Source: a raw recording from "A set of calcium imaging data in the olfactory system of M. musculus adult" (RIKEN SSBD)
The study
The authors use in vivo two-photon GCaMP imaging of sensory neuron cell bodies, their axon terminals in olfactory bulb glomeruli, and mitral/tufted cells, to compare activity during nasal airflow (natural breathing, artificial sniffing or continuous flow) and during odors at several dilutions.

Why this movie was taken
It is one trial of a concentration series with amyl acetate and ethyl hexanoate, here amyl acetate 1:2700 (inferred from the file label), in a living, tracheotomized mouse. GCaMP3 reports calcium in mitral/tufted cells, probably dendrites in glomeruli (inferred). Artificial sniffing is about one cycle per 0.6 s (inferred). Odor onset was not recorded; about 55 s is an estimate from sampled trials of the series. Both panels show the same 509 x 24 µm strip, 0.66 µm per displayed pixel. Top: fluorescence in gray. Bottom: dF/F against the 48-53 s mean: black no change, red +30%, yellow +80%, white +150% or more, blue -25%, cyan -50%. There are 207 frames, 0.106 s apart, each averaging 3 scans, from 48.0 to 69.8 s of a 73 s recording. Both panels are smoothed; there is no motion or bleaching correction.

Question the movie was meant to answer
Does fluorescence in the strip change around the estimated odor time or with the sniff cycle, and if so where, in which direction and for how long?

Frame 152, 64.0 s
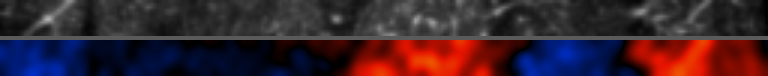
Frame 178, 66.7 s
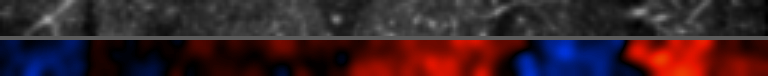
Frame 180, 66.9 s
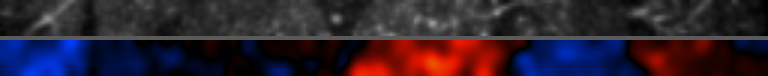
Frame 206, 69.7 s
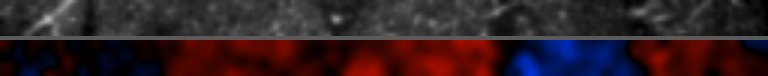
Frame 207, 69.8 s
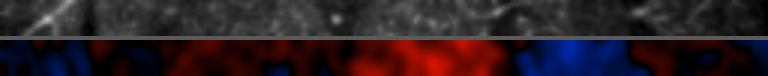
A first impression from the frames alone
The rounded glomerulus reverses its sniff phase between the odor response and the late phase. During odor its peaks follow the far end by about 0.1 s. From about 63.8 s they follow by about 0.4 s of a 0.6 s cycle, while it sits about 15-34% above its mean. Its dips now fall where its peaks used to be, and at 66.9 s and 69.8 s it rises while the far end falls. The notes find the same shift in all three acetate trials and in no hexanoate trial. Possible causes are a raised tonic level cut by inhalation-locked inhibition, or a late, exhalation-phase input such as odor released from mucus. A phase code that depends on odor history would be new for this dataset.

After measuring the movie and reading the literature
After odor, one glomerulus runs opposite to neighbors
In three of three amyl acetate trials in one mouse, one cluster of smell-relay dendrites stayed brighter after the odor but now dimmed near the point in each artificial sniff where it used to brighten, while the clusters on the left and at the far end kept close to their usual rhythm; why is untested.

The tests that would settle the cause cannot be run on these files: sniff pressure, sensory-terminal imaging, GABA block, altered sniff rate and axial motion correction. What follows is one glomerulus in one mouse.

Dendrites in this strip follow the artificial sniff even without odor. Before and during odor the rounded glomerulus was never antiphase to the left glomeruli (0 of 85 cycles in five movies). From 63.6 to 69.6 s after amyl acetate it was antiphase in 27 of 27 cycles over three trials, and in 0 of 18 after ethyl hexanoate; measured against the near-left glomerulus alone it is 26 of 27. Its lag behind the far end goes from 107 ms to 68 ms during odor to 381 ms late. The left glomeruli and the far end contain no inverted patches in any acetate trial.

Could processing have made it? Averaging three scans blurs all regions equally. The result stands without my high-pass filter, and a synthetic normal-phase rhythm placed on the glomerulus's own slow trace stays normal (0 of 9). Bright and dim pixels invert alike, and in-plane sniff motion is about 0.02 um. The strip is a single plane, so a glomerulus-specific focus effect is unlikely but not excluded. The excerpt ends at 69.8 s, so recovery is not seen.

The simplest reading is that inhalation now lowers calcium where it used to raise it. Several measurements limit this. The late phase is 37-48 ms off an inverted baseline and 37-68 ms off an inverted odor phase on the clock, in all three trials; it fits inverted odor phase only relative to the far end. Modulation does not follow elevation within the glomerulus, and the most elevated trial has the weakest rhythm. Right after offset the glomerulus is still bright without stable inversion. In hexanoate it is raised with normal phase. The inverted zone runs into the neighboring gap.

A second glomerulus inverted at once after offset and faded with its activity, but in 1 of 3 trials, at the strongest dose. That fits retained odor diluted by each clean sniff as well as inhibition of tonically active dendrites.

Inhalation-linked dimming, even to clean air, is known in sparse single cells (PMC6597857). What is left as new is a whole glomerulus changing from sniff peaks to near-antiphase after an odor. A history-dependent phase code is too strong a name: odor-evoked phase shifts are known (PMC7378796), and the far end shows a near-reversal during hexanoate 1:900 (5 of 7 cycles). The likely source paper and the 2013 afterimage paper could not be read.

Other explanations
1. Late excitation timed to exhalation or the pause, e.g. odor released from mucus (about 20%). For: a late peak and an early dip look alike at 0.106 s sampling; late phase is not an exact inversion. Not testable without pressure.

2. A fixed or fractional delay of about 0.3 s in the same excitation (about 8%). Changing sniff rate would decide; not done here. Against: slow indicator filtering alone cannot give near 180 degrees.

3. Focus or motion (about 5%). The required axial correction or calcium-insensitive marker cannot be run on one plane. Against: in-plane sniff shift in G1 late is at most 0.10 px, about 0.02 um; bright and dim pixels of G1 invert alike (main 296 and 318 ms, both 9/9; at 1:900 276 ms 9/9 and 292 ms 7/9); absent in hexanoate.

4. Display, filter or excerpt (about 2%). See full report; a synthetic normal-phase rhythm on G1's real slow trace is not turned over (0/9 in each movie).

5. Vascular or neuropil spread (about 3%). Against: all G1 patches invert and the left glomeruli and G3 do not. For: the inverted zone runs into the adjoining gap.

6. An odor-specific phase reappearing rather than an after-effect. In hexanoate 1:900 G3 is shifted to about 205 ms during presumed odor, antiphase in 5 of 7 cycles, so near-reversals are not unique to acetate or to the post-odor time.

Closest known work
Nearest that I opened: PMC6597857 (passages read). Same: under artificial inhalation, some mitral and tufted cells dim with each inhalation, also in clean air (21 of 231 superficial tufted, 2 of 89 mitral), best seen when activity is raised. Left as new: one whole glomerulus going from sniff peaks to near-antiphase after an odor, in 3 of 3 trials of one mouse.

PMC7378796 (passages read): odor-evoked phase shifts in putative mitral cells and hyperpolarization after inhalation in putative tufted cells; no post-odor reversal in the passages read.

PMC8059884 (passages read): suppressed mitral/tufted calcium nearly always came with suppressed glutamate input; favors an input-level cause.

PMC8578712 (passages read): suppression persists when presynaptic GABA-B is blocked and vanishes with glutamate blockers.

PMC5179112 (passages read): respiration gates sensory responses and shifts activity across the cycle.

PMC6397952 (passages read): single-sniff coding of concentration steps; no phase reversal in the passages read.

PMC3610170 (passages read): mitral/tufted glomerular calcium follows sniff timing; offset responses can follow sniff bursts.

PMC3761593, Patterson, Lagier and Carleton 2013, odor afterimage: not available, known only by title from PMC8369031. It may report something closer.

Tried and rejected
A motion script failed on a library argument and was rerun. Withdrawn after the check in a check: 'constant latency' (misses exact inversion by about 40-70 ms on the clock); 'reversal goes with activity outlasting the odor' as a rule (G1 modulation does not track elevation; hexanoate elevation keeps phase); 'sharply bounded by the glomerulus' (inverted zone enters the adjoining gap and, at 1:900, G2). Rejected: filter or slow-envelope artefact (synthetic control 0/9). Judged weak: G3 rebound as the sole cause. Bootstrap comparisons to an inverted phase in hexanoate are mostly uninformative because intervals span the whole cycle: there is no inversion there to measure. The reader's 'no hexanoate trial' holds for G1, not for G3 during hexanoate 1:900.

